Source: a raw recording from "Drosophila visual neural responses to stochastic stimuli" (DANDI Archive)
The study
The authors alter ion channel expression in single cell types of the fly motion-detection circuit and image direction-selective T4 (light-edge) and T5 (dark-edge) neurons in the optic lobe by two-photon microscopy, while living flies view visual stimuli. T4 receives excitation from Mi1 and Tm3 and inhibition from Mi4 and CT1.

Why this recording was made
It is one of many, covering several manipulations, collected to ask how input timing sets speed tuning. This female overexpresses the potassium channel slowpoke in Tm3; T4 and T5 express GCaMP6f (brighter when calcium rises). Left: fluorescence, fixed contrast. Right: dF/F against each pixel's 25th percentile in this clip, -29.6% (black) to +608.9% (white), dim pixels damped. The clip covers the first 59.69 s (raw frames 1-780 of 12762), four averaged per movie frame, about 0.31 s apart, assuming 13 Hz (the series header says 3 Hz, taken as an error); brief events are blurred. Smoothed by 1 px, enlarged 2x. Frames appear already motion-corrected: black margins and jumps can occur. Horizontal stripes or uniform flicker are probably stray stimulus light. Stimulus content and times, scale and orientation are not given; no structures are labelled. The clip was not chosen for its content and may be uneventful.

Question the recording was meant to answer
How do T4 and T5 calcium signals behave during visual stimulation when slowpoke is overexpressed in Tm3?

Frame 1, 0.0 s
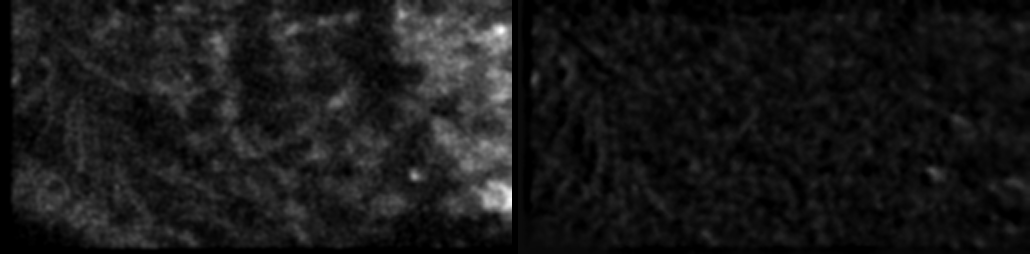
T4 and T5 neurons are the first direction-selective cells in the fly's motion pathway. From other work, T4 dendrites in the medulla compare light-edge signals from neighbouring points in space, T5 dendrites in the lobula do the same for dark edges, and both send axons to the lobula plate, where four layers sort them by preferred direction. T4 combines excitation from Mi1 and Tm3 with inhibition from Mi4 and CT1, so the relative timing of these inputs should help set the speed it prefers. Slowpoke is a calcium-activated potassium channel; extra copies in Tm3 would probably hasten its repolarization and shorten or weaken its drive to T4. T5 relies mainly on other Tm cells, so any direct effect should fall on T4.

At this moment the population is near its resting calcium level: GCaMP6f dF/F is low almost everywhere, with only a few small, weak spots beside the brightest tissue. That tissue is probably densely labelled neuropil, while the fine strands opposite look like neurites and a faint ring there may be a cell body. Its brightness alone could reflect indicator density rather than activity. T4 and T5 cannot be told apart here, and whether a stimulus is on is unknown.

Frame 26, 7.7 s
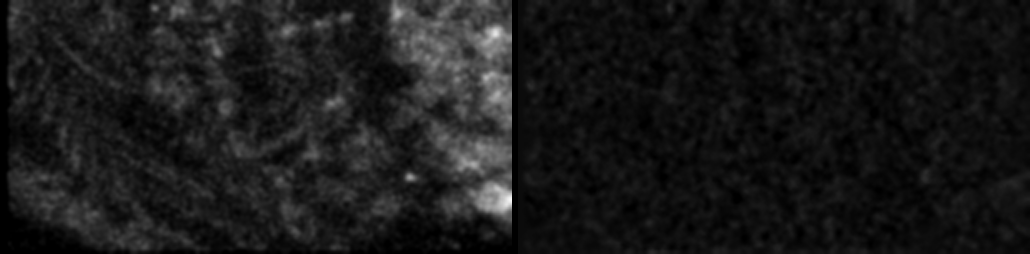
The T4 and T5 population stays near baseline calcium for most of these eight seconds, after a faint, brief response at the very start. At 0.6–0.9 s a few long parallel fibres brighten slightly, reaching roughly 80% dF/F where later frames show about 30%, and at 1.2–1.5 s small spots near the tissue's lower margin do the same; both are gone by about 2 s. The tissue hardly moves in these frames, so weak calcium is the likelier cause, perhaps the tail of a response that began before the recording. The spots beside the dense neuropil at 0 s come with outlines of many structures, so a slight tissue shift explains those at least as well. After this, GCaMP6f dF/F stays low across the dense tissue and the finer neurites. A curved neurite in the middle sharpens and fades without a dF/F response, probably as it moves through the focal plane.

In other work, T4 and T5 respond little without motion in their preferred direction, because their threshold and inhibition suppress weak or poorly timed input. Quiet here therefore fits the absence of an effective stimulus. It cannot be credited to slowpoke in Tm3, which should in any case largely spare T5.

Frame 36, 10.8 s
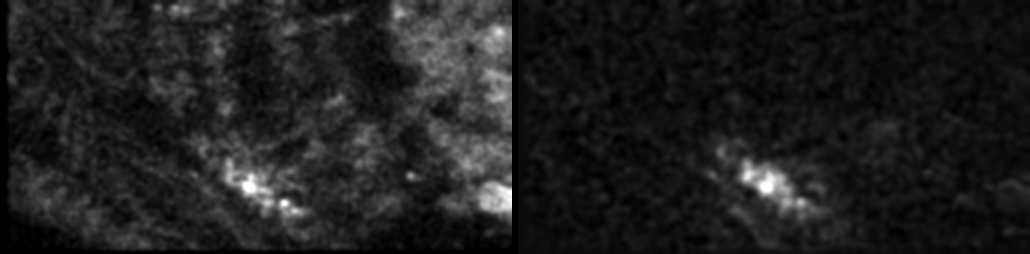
A local group of T4 and/or T5 neurites now becomes strongly active. Calcium first rises in a small patch near the tissue edge, barely visible at 9.8 s and clear by 10.2 s. By 10.8 s a brighter, elongated cluster farther inward dominates, with GCaMP6f dF/F near the top of the scale at its core, while the first patch has largely dimmed. The surrounding tissue stays in place and near baseline, so a tissue shift is an unlikely cause.

Neighbouring columns view neighbouring points in space, so the inward shift probably reflects a moving edge recruiting successive cells across the retinotopic map. A few cells responding one after another to separate local stimuli could look similar. The densely labelled neuropil barely responds, so its brightness was mostly indicator. If these are T4 cells, their drive survives slowpoke overexpression in Tm3; if T5, the response says little about the manipulation.

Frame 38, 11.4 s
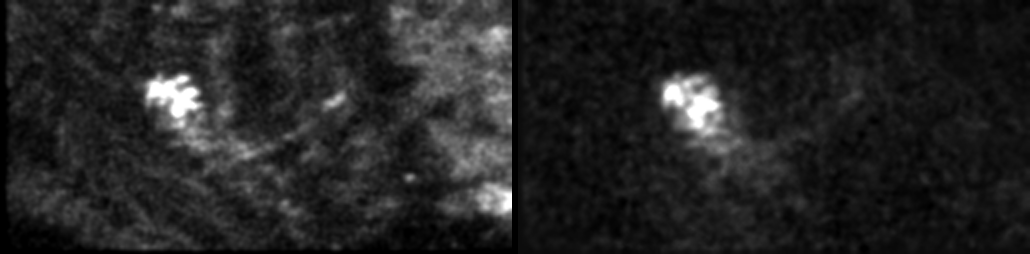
The active zone keeps travelling, passing from one group of T4 and/or T5 neurites to the next along a narrow, curved band, away from the densely labelled neuropil. At 11.1 s calcium is raised in a row of small spots, probably boutons or fine branches of several cells; by 11.4 s a compact group at the far end is near the top of the dF/F scale, while the group active at 10.8 s is almost back to baseline.

This orderly handover strengthens the moving-edge reading. Spread within one neuron should be faster and would not leave silence behind it. The drop within about 0.6 s suggests each cell is driven only briefly, as GCaMP6f itself takes a few tenths of a second to decay. Confinement to one band would fit a single lobula plate layer, though this is a guess.

A curved neurite joining the band brightens with a faint dF/F rise, possibly calcium in a connecting process, although a focal shift could contribute.

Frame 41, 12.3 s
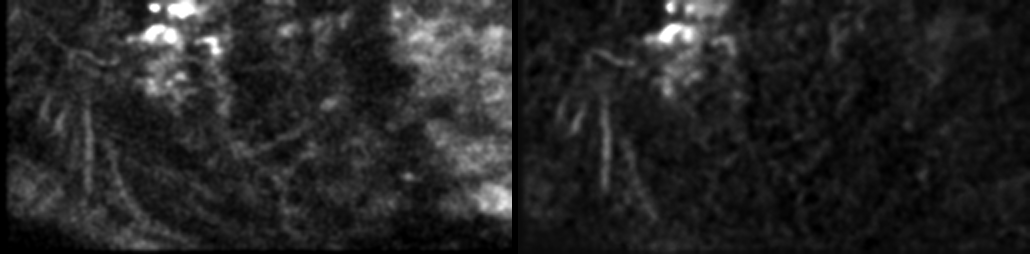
The wave of activity keeps passing to neighbouring T4 and/or T5 neurites, and now also appears in the thin processes beside them. The compact group peaks at 11.7 s as calcium starts to rise in a small spot beyond it. That next group is strong at 12.0 s, and by 12.3 s the strongest GCaMP6f signal has moved on to the edge of the field, leaving the first group dim.

The processes follow a similar order: one long curved strand brightens at 11.7 s, its neighbour joins at 12.0 s, and by 12.3 s the neighbour and shorter strands beyond it lead while the first fades. Unlike the earlier focal flickers, these have clear dF/F rises in otherwise stable tissue, so calcium is the likelier cause. They are probably axons or other connecting fibres of T4/T5 cells in retinotopic order, so an edge sweeping the visual field would recruit them in turn. The signal does not show whether their slowpoke-overexpressing Tm3 input has changed that timing.

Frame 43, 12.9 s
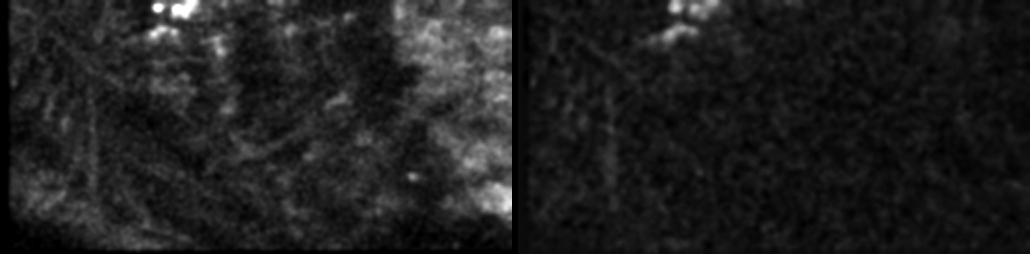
The response is ending in this plane, in the order in which the T4 and/or T5 cells were recruited. The diffuse patch behind the front has lost most of its calcium signal by 12.6 s, and the curved group ahead of it declines steadily but is still raised at 12.9 s. The spots at the field's edge stay strong through 12.6 s, one even brightening, and dim last. No new group inside the field lights up, so the edge has probably moved on to cells outside the view, although the stimulus stopping would look similar.

The thin processes fade too: the long strand weakens first, while the short ones beyond it hold on until 12.6 s. A slight tissue shift may exaggerate the fading of the wavy neurite.

Much of this decline could be calcium clearance and GCaMP6f unbinding after excitation stops, so its rate is a poor measure of any change in Tm3 timing.

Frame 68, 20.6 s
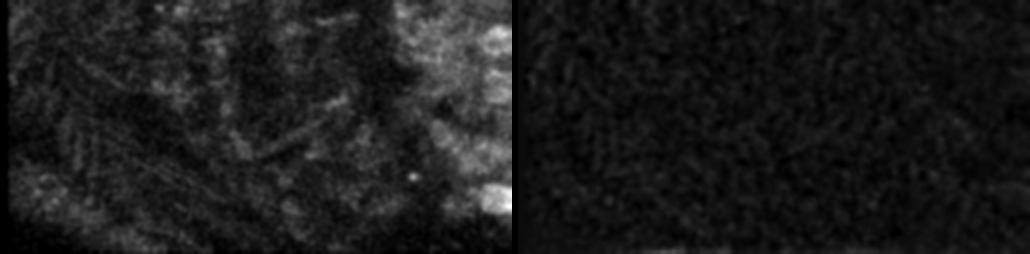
The responding cells have cleared their calcium load and returned to rest, and no cells in this plane have been recruited again. By 14.2 s the spots at the field's edge are back near baseline, and the last trace of the curved group is gone by 15.4 s. Recovery within about 1 to 2 s fits calcium extrusion and GCaMP6f decay once drive stops, with no sign of lingering excitation. The thin processes also fall silent but stay visible in the fluorescence, so they have lost calcium signal rather than simply left the focal plane.

One thing does not return: a faint background rose across the whole field during the wave and stays up through this silence. It adds about the same amount to dim and bright tissue, as stray screen light would and a calcium rise would not, so the screen has probably become and stayed brighter. A light edge therefore probably drove the wave. In other work T4 responds to light edges and T5 to dark ones (PMC5582866), so the active cells are more likely T4. If so, their drive survives slowpoke overexpression in Tm3. The quiet then means the edge has passed and nothing else is moving over these cells' part of visual space.

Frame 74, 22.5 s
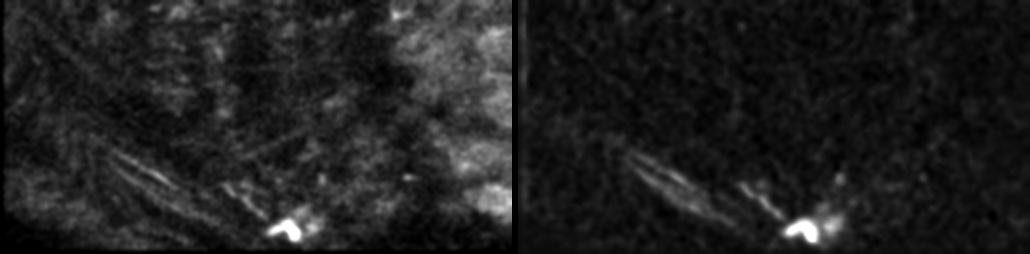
A second T4 and/or T5 response begins after about eight seconds of quiet, showing that these cells can still be driven. Calcium is at baseline through 21.8 s. By 22.2 s GCaMP6f dF/F has risen in a compact group at the tissue's lower margin, weakly along an arc toward the densely labelled neuropil, and in one long process. By 22.5 s the group's core reaches the top of the scale, most of the arc has faded, and a wavy neurite reaching farther into the tissue lights up beside the group, probably belonging to the next cells in line.

The site is close to where the first wave began, but the fibres are different: long, shallow parallel strands light up now, while the steep strands that accompanied the first wave stay dark. A neurite should light up whenever its own cell is driven, so a different set of cells is probably responding, for example T5 instead of T4 or another directional subtype.

The strong response shows effective drive, but it does not yet reveal slowpoke's effect.

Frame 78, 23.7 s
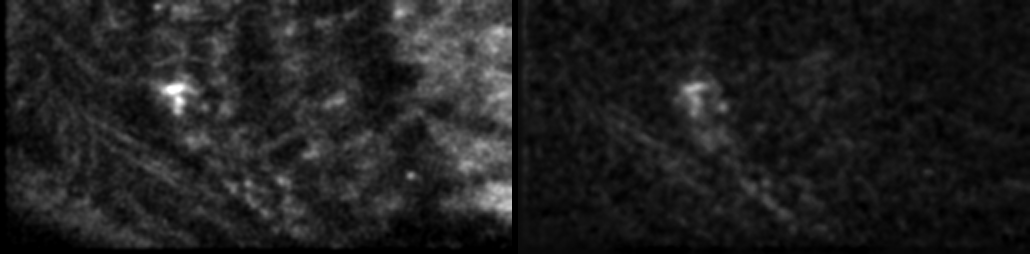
The second response is also a travelling wave: T4 and/or T5 neurites pass activity from the lower margin into the tissue, along nearly the same band and in the same direction as the first. The first group has dimmed by 22.8 s, when the wavy, beaded neurite beside it peaks; calcium then leads in a branched cluster farther on at 23.1 s, and by 23.7 s in a compact group beyond that. Within this shared band the active spots only partly coincide with those of the first wave, which fits different cells of the same preferred direction ending in one lobula plate layer.

A faint patch nearer the dense neuropil shifts roughly in parallel through 23.1 s, possibly the same edge mapped in another layer. The shallow parallel fibres peak at 22.8 s, one curving toward the active band, and have mostly faded by 23.7 s, supporting their role as connecting processes of the active cells.

The dF/F front is weaker at 23.7 s than at its start, perhaps from less effective drive or higher resting fluorescence there. Without stimulus speed or a control, slowpoke's effect remains unresolved.

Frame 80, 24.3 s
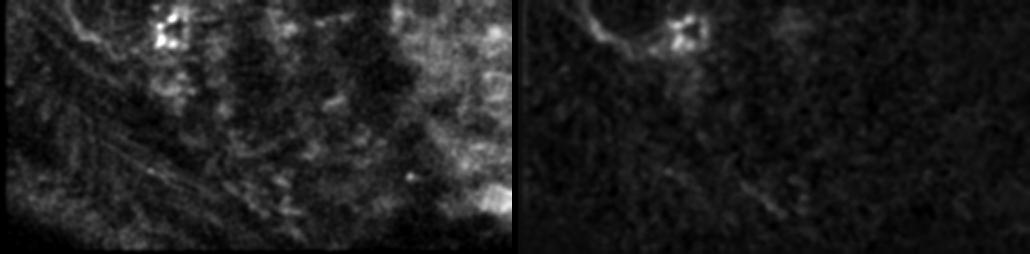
The wave has passed to another group of T4 and/or T5 neurites, now at the upper edge of the field. At 24.0 s calcium is modest and shared between the fading group and the next one, and by 24.3 s the new group leads as several strong GCaMP6f spots around a dark centre. These may be boutons or fine branches clustered around an unlabelled process, perhaps a target cell's dendrite. The front regains strength here; the 24.0 s dip probably reflects the handover between groups.

A curved neurite running to the active cluster brightens with it, from a faint trace at 24.0 s, and is probably the axon, cell-body fibre or a main branch of a newly recruited cell, though a slight focal shift may add to its sudden appearance. The earlier fibres have nearly faded.

The faint patch nearer the dense neuropil also advances in parallel, strengthening the idea that one edge is mapped in two places.

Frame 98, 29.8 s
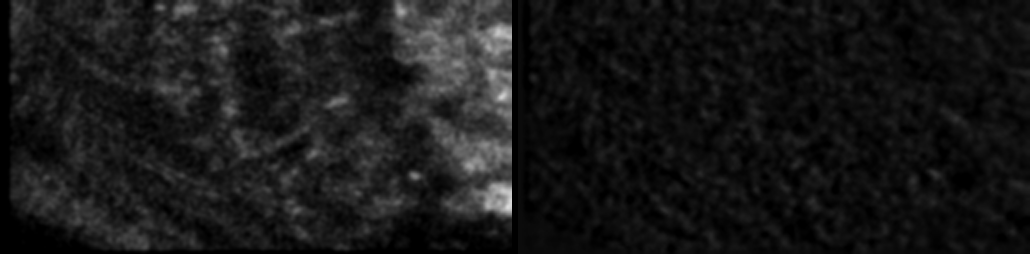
The second response has ended: the neurites at the upper edge have gone from strong calcium signal to baseline by 25.2 s, and no group in this plane is recruited again through 29.8 s. The wave had already reached the field's edge, so the moving edge probably passed on to cells outside the view.

The stray background light, raised since the first wave, falls back to its starting level by about 25–26 s and stays there. The screen has therefore probably darkened, making the second stimulus a dark edge, the kind that drives T5 rather than T4. That would explain why this wave lit different fibres from the first: the steep strands would belong to T4 cells and the shallow parallel ones to T5 cells, with both types ending in the same band. This is an inference from leaked light, not a stimulus record. If it is right, the second response bypasses T4, where slowpoke in Tm3 should act most directly.

A near-complete fall within 0.9 s is quicker than the final clearing of the first response. The curved neurite also disappears from the fluorescence while a different neurite in the middle sharpens, so a slight focal shift may contribute, and the fall is not a clean measure of how fast drive ended.

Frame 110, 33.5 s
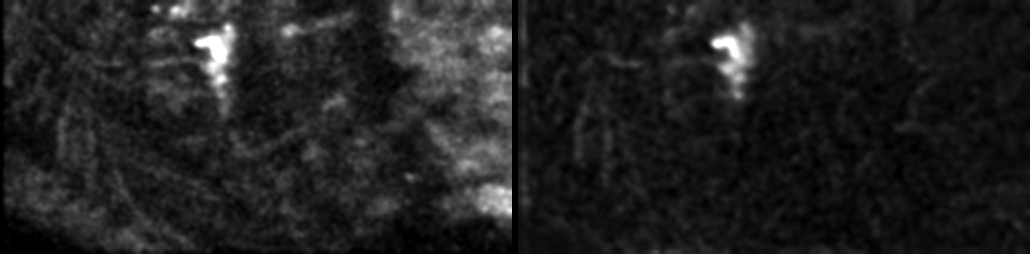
A third response begins: after about eight quiet seconds, T4 and/or T5 neurites near the upper edge of the field go from baseline at 32.9 s to the top of the GCaMP6f dF/F scale by 33.2 s. At 33.2 s calcium is high in a compact group, in spots at the very edge of the field and in a thin process leading to the group. By 33.5 s the edge spots and the process are fading, while the group has become hook-shaped and extends farther into the tissue, so activity is already moving inward from the edge.

The group does not lie where the second wave ended. It sits in the next band toward the dense neuropil. In other work the lobula plate's T4 and T5 terminals form four layers with different preferred directions (PMC5582866), so a neighbouring layer has probably been engaged by another direction of motion. The steep strands seen with the first wave brighten weakly, and the shallow ones do not, though a slight tissue shift makes this less secure.

Onsets near 10, 22 and 33 s suggest regularly repeated stimuli. Strong drive persists; whether slowpoke in Tm3 alters it cannot be judged without knowing cell type or stimulus.

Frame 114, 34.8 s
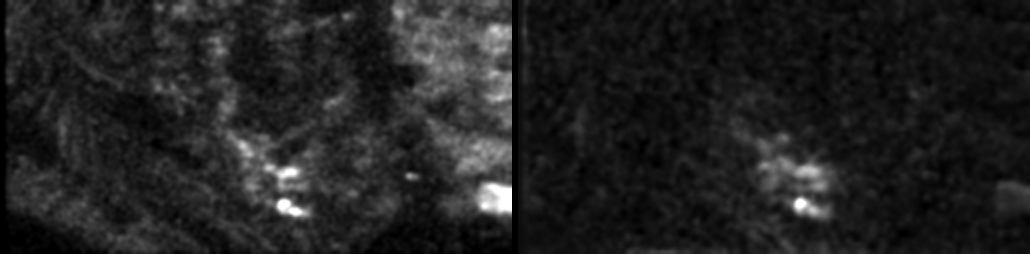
The third response is also a travelling wave, and it runs opposite to the first and second: T4 and/or T5 neurites hand activity from the upper edge toward the lower margin. GCaMP6f dF/F leads in a column of spots below the hooked group at 33.8 s, reaches the bend at 34.2 s, follows a beaded, branched stretch at 34.5 s, and peaks in two compact groups by 34.8 s. Each group fades within about 0.6 s.

Throughout most of its course the wave keeps to the band next to the one used before, on the side of the dense neuropil; the two converge only near the lower margin. Opposite directions in neighbouring bands are what adjacent lobula plate layers with opposite preferences would give, and weak selectivity of one cell set would not explain the offset.

The fibres are recruited in order too: a steep strand leads at 33.8 s and a separate bundle nearer the lower margin by 34.5 s, probably axons or cell-body fibres of successive cells. A side process with a bright tip lights briefly at 33.8 s. A new rise in the dense neuropil at 34.8 s is too brief to interpret. Slowpoke's effect remains unresolved.

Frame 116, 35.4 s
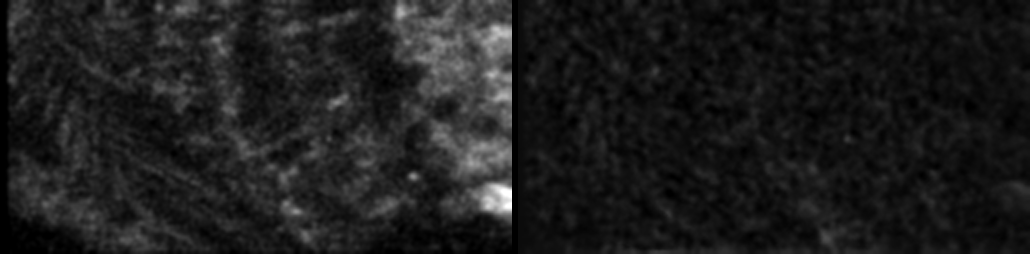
The third response is ending: the last T4 and/or T5 neurites in the wave lose their calcium signal within about 0.6 s, and no strong successor lights up. By 35.1 s GCaMP6f dF/F has dropped steeply in both compact groups, with the group nearer the lower margin holding on slightly longer, and by 35.4 s both are near baseline. A weak spot still closer to the margin has just risen, and is visible in the fluorescence too, so it may be the next cell being recruited, but one frame cannot establish that.

This wave fades close to where the second began, as expected if an edge has crossed the same strip of visual space in reverse and driven the neighbouring layer on its way out, although the stimulus stopping would look similar.

The parallel fibres sharpen without a matching dF/F rise, so a focal shift may exaggerate the fall, which is therefore not a clean readout of slowpoke's effect. The rise in the dense neuropil also wanes, remaining too weak to call a response.

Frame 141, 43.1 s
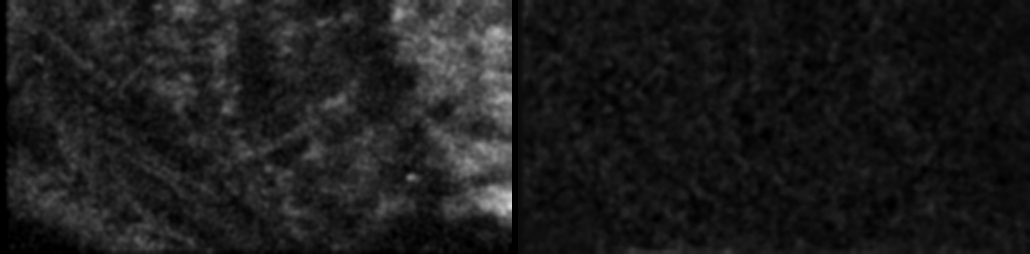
The T4 and T5 population returns to resting calcium, and no further strong group in this plane is recruited through 43.1 s. The weak spot near the lower margin first grows, peaking at 35.7 s at about 200% dF/F, and is near baseline by 36.6 s. It is the next site along the wave's path, so it was probably the last cell in view to be driven, weakly, as the edge left. The dense neuropil's faint rise has cleared by then.

The stray background light has stepped up again across this wave and stays raised, as it did after the first. The third stimulus was therefore probably another light edge, moving the opposite way, and the active cells are more likely T4. The return of the steep strands, rather than the shallow ones of the dark-edge wave, agrees with this.

Faint dF/F outlines along the parallel fibres at 37.8 s match their sharpening in the fluorescence and do not spread, so slight tissue movement explains them better than activity. The long silence again fits separate stimulus presentations. The cells show no visible spontaneous waves, but without a control this cannot be credited to slowpoke in Tm3.

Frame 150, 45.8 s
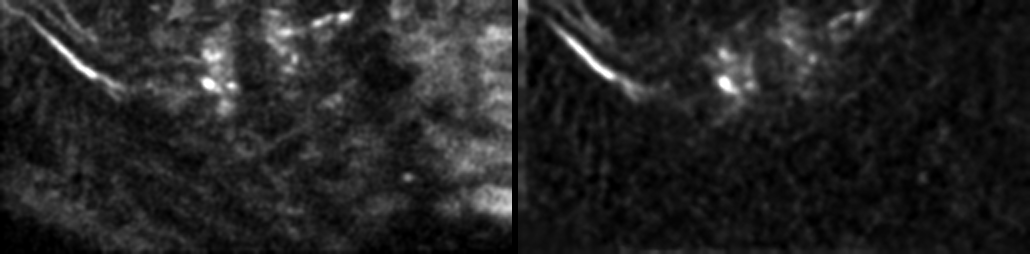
A fourth response begins after another long silence, and this time T4 and/or T5 neurites are recruited in at least two places. Calcium is at baseline through 44.9 s. At 45.2 s GCaMP6f dF/F is already raised in a compact group near the upper edge, in the same band as the third wave, and only weakly elsewhere. By 45.5 s weaker patches and a beaded neurite closer to the dense neuropil, and the long fibres, have joined. By 45.8 s the first core has dimmed while a spot farther inward nears the top of the scale, and the neighbouring patch advances in step.

This parallel advance strengthens the idea that one edge is mapped in two places, perhaps two lobula plate layers. The band and inward direction are those of the third wave, yet the fibres are not: shallow strands light up now, as in the second wave, and the steep ones stay silent. The cells are therefore probably different from those of the third wave but share their preferred direction.

One fibre bends toward the compact group and brightens strongly, so it is probably an axon, cell-body fibre or branch of an active cell. Onsets near 10, 22, 33 and 45 s further support regular stimulation. Drive again recovers fully, but slowpoke's effect remains unresolved.

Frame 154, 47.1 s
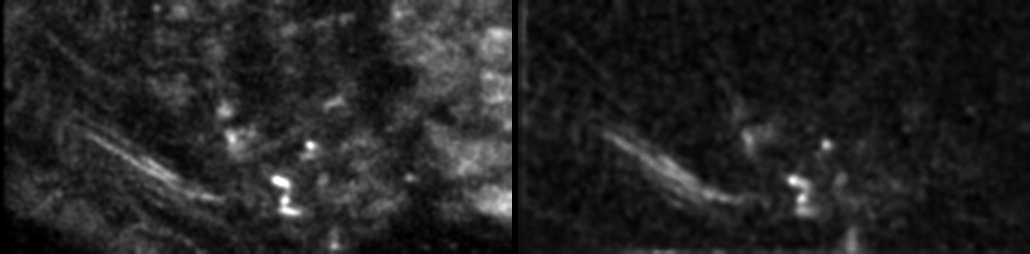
The fourth response is now clearly a travelling wave, with T4 and/or T5 neurites passing activity from the upper edge toward the lower margin, in the same direction and along the same band as the third. Calcium fills a branched cluster of swellings by 46.2 s, probably boutons of one or a few cells, and extends slightly farther along it at 46.5 s while fine branches ahead show a weak dF/F rise. By 46.8 s the cluster is fading and a compact group beyond it leads; by 47.1 s that group dims too as a spot appears at the lower margin.

The fibres hand over in the same order: the first strand fades as a separate parallel bundle takes over, peaking around 46.5–46.8 s, which fits axons or cell-body fibres in retinotopic order. They are the shallow strands of the second wave. The band thus follows the direction of travel and the fibre set does not, as expected if T4 and T5 cells with one preferred direction share a layer but reach it by different routes.

The patch nearer the dense neuropil advances until 46.5 s, then shrinks to isolated spots, so the second map is only partly supported. Slowpoke's effect still needs a control.

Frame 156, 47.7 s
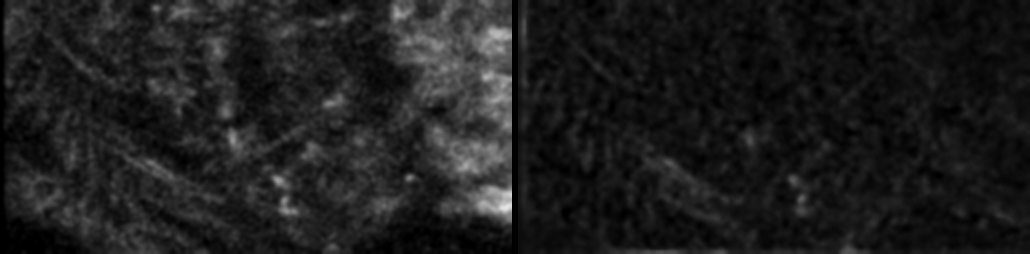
The fourth response is ending, and the T4 and/or T5 neurites go quiet roughly in the order they were recruited. By 47.4 s GCaMP6f dF/F has collapsed in the compact group and the neighbouring spots, while the spot at the lower margin holds on and becomes the strongest site. By 47.7 s it too is nearly gone, and only weak signal remains in the compact group. The edge has probably carried the response out of view, as in the third wave, though the stimulus stopping would look similar.

The main bundle of fibres loses most of its signal in one step, while the strands alongside it change less and become relatively prominent at 47.4 s. This weakly suggests a last handover between axons.

Fine strands sharpen across the field at 47.7 s and the margin spot vanishes from the fluorescence as well, so a slight tissue shift probably exaggerates the final drop. This decay is therefore not a clean readout of slowpoke's effect.

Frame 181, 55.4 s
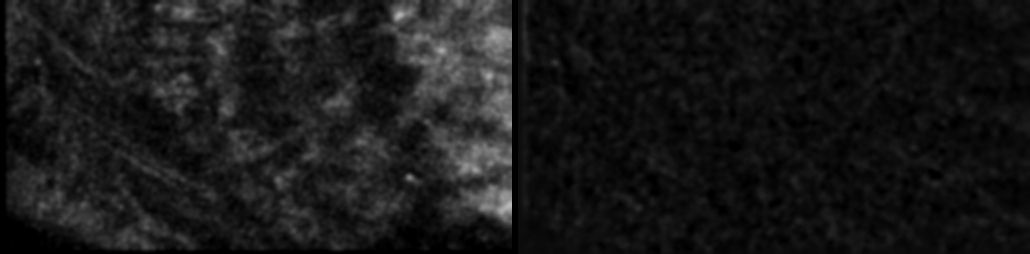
The T4 and T5 population returns to resting calcium, but one compact group of neurites beyond the branched cluster recovers more slowly than its neighbours. Its weak, hook-shaped GCaMP6f dF/F signal stops falling near 150% at 47.7 s, stays there to about 48.6 s and then fades, reaching baseline by about 50.5 s, while the fibres are almost silent by about 50 s. This tail outlasts GCaMP6f's own decay, so it could reflect slow calcium clearance or weak continuing drive. However, the same hook stays sharp in the fluorescence meanwhile, so a slight focal shift may have exaggerated it.

The stray background light, high since the third wave, drops by about 49 s and stays low, as it did after the second. The fourth stimulus was therefore probably a dark edge and the active cells more likely T5, which fits the shallow fibres shared with the second wave.

The faint outlines across the field at 54.2 s come with displaced tissue and disappear by 55.4 s, so movement explains them better than calcium. No new group is recruited, which fits the earlier spacing of 11 to 12 s between onsets. Neither the tail nor the silence can be assigned to slowpoke in Tm3, least of all if these cells are T5.

